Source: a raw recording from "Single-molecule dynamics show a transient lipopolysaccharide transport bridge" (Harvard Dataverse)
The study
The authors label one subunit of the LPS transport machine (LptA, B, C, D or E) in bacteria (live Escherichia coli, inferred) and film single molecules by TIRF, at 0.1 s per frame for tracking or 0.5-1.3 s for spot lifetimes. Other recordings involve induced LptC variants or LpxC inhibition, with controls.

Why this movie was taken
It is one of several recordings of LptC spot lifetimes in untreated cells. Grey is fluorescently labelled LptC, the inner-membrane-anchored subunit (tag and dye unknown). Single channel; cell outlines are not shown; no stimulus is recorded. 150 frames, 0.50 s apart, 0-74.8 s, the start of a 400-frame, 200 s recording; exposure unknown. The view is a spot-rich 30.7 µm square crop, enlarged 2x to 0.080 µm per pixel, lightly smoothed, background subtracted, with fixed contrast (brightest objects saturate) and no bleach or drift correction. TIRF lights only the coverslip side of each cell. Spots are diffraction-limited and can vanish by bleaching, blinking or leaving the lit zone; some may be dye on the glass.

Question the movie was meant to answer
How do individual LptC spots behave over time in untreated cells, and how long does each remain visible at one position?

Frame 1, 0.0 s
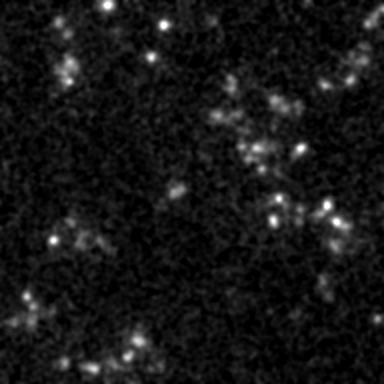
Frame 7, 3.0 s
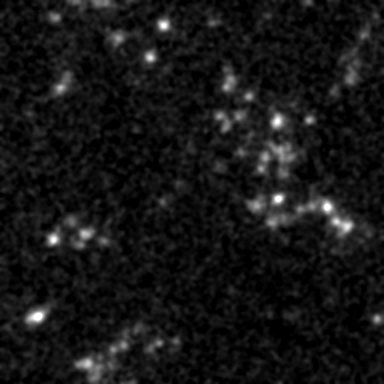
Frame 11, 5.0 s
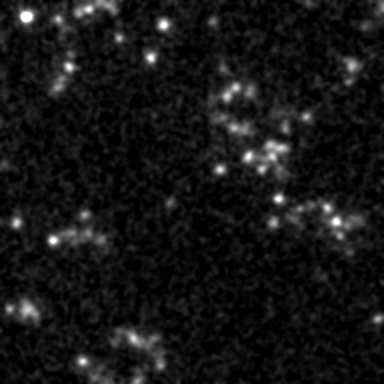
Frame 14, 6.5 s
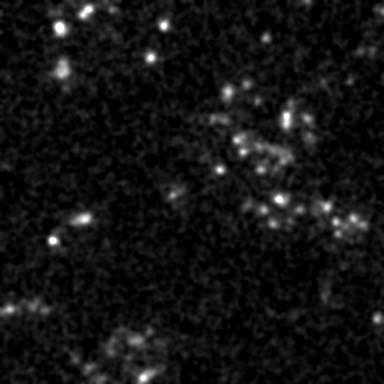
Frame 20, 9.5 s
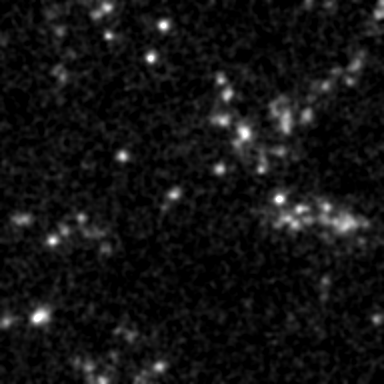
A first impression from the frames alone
The supposed dye on glass behaves like a few LptC molecules confined to a small diagonal strip, perhaps a sparsely lit cell. The notes date this spot from about 8 s and offer glass-bound dye. The sheets show signal there already at 0.0 s, and it alternates among a compact spot (8.5 s), a streak (10.5-11.5 s), a resolved pair (21.1, 51.2, 59.7 s) and a streak again (57.2, 70.3 s). The elongation keeps the same diagonal axis, and the signal stays within about 1-2 µm along it. A fixed dye should not do this. A poorly lit E. coli cell, a cell pole touching the glass or a membrane fragment holding one or two mobile LptC would fit. With so few molecules it could be the cleanest place in this crop to follow individual LptC stopping and moving.

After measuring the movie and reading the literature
A supposed dye speck is probably a cell
A lone spot that might have been dye on the glass is one fixed spot plus 45 brief detections, all along the same narrow 2.8 micrometre line, which is what a single bacterium carrying labelled LptC would look like, although no cell outline exists to prove it.

What is missing comes first: there is no cell outline for this field and no faster recording, so that the object is a cell, and that its light is LptC, are inferences.

The reader suspected that a spot between two cell groups was a few LptC molecules in a strip rather than dye on glass. The pixels show two parts. After drift correction (0.37 um, nearly along the same diagonal), 137 of 182 localisations sit at one central site and 45 lie elsewhere. All 45 fall within 0.42 um of one axis over 2.8 um, with transverse SD 0.18 um; none of 5,000 random-angle simulations was as narrow. Clear glass spots gave 5 and 3 such events. Two other controls gave 12 and 14, but on 1 and 3 fixed neighbouring sites; the strip needs 9 sites of 0.24 um radius. Raising the threshold keeps every event on the axis; lowering it to 40 adds noise everywhere. A single fixed dye, or two fixed blinkers, does not explain the object.

In a companion movie with a phase still, 5 labelled single-width cells are 2.9-3.7 um long and confine 46-220 localisations with transverse SD 0.19-0.28 um. The strip is similar, or slightly narrower. A cell with few visible LptC molecules is therefore the simplest reading, at about 85%; a fragment of the same length remains possible. Poor lighting is not needed.

Some results go against the reading. The fixed spot holds 132 frames, while the top site in 14 comparison objects holds 1-57. That makes dye beneath the cell a real rival, about 35%. In its favour as LptC, the site has no peak in frames 2-13, then fills at 6.5 s, disappears for frame 123 and returns. Dye can also blink or land late. Other persistent sites exist here (15 of 69 with runs of at least 60 frames), at least two on glass. The one other5 cell that might have shown sparse labelling fell to background at the stricter threshold.

Smoothing, 2x enlargement and projection widen spots, and drift lengthens projections, but neither can place separate peaks 1 um apart on one line in single frames.

As 26 of 34 off-centre events last one frame, this is not a good place to watch molecules stop and move at 0.5 s. The source paper could not be opened; its record concerns LptC spots and a transient bridge. The nearest paper opened reports sparse mobile membrane foci in single E. coli by TIRF. What remains is a small correction: treat this object as a probable cell, and do not use its central spot as a glass reference.

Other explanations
(1) Fixed dye alone: rejected for the whole object (45 off-centre against 5 and 3; all on one axis). (2) Two fixed blinkers: under 3%; 9 sites are needed at 0.24 um, and two-component residual is 3.47 times empty background against 2.02-2.03 at glass. Several fixed blinkers on one line cannot be formally excluded, since most events last one frame. (3) Dye under the cell as the central spot: about 35%. For: stationary in the glass frame, 0 of 14 comparison objects similar, glass spots as persistent (150 frames) nearby. Against: no peak in frames 2-13, and it sits on the rod axis near mid-length. A blink or late arrival of dye could explain the first. (4) Membrane fragment, tube or debris: about 10%; same length not excluded. A pole alone would not give a 2.8 um line. (5) Drift: moves 0.37 um along the diagonal and lengthens raw projections, but cannot give 2.8 um or two peaks in one frame. (6) Poor lighting: not needed, not tested.

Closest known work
PMC4276291 (opened at search words), the nearest opened: TIRF of a weakly induced GFP membrane protein in E. coli, typically one to two mobile foci per cell. Same: sparse mobile foci in single cells. Different: model protein in multi-molecule foci; no dominant fixed spot in the passages read. PMC5147803 (opened at search words): TonB and FepA in live E. coli, confined within 0.27 and 0.18 um. Same: single envelope proteins with restricted motion. Different: sub-cell domains, not the cell outline; not LptC. PMC13742822 (opened, no match) and PMC12738788 (opened): Lpt structures, no tracking in passages returned. PMC10842706: source, could not be opened. Left as new: only the reclassification of this one object.

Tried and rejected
Raw kymograph: the central spot's slide follows stage drift. Width by FWHM: the glass spot image is itself about 0.69 um wide, so not diagnostic. Controls (229,22) and (220,168) were first set aside as having neighbours; checked, and their peaks fall on 1 and 3 fixed sites. First phase-cell counts used a looser threshold (99th percentile); repeated at 99.5th, they fell to 2-289 and the cell I had called sparse dropped to background. Persistence: 15 of 69 bright sites in this crop run at least 60 frames and the centre ranks fifth (109 frames), but at least two of those are glass. Not run: diffusion fits and track linking (26 of 34 events last one frame); an unsmoothed or 0.1 s version of this field is not available here.

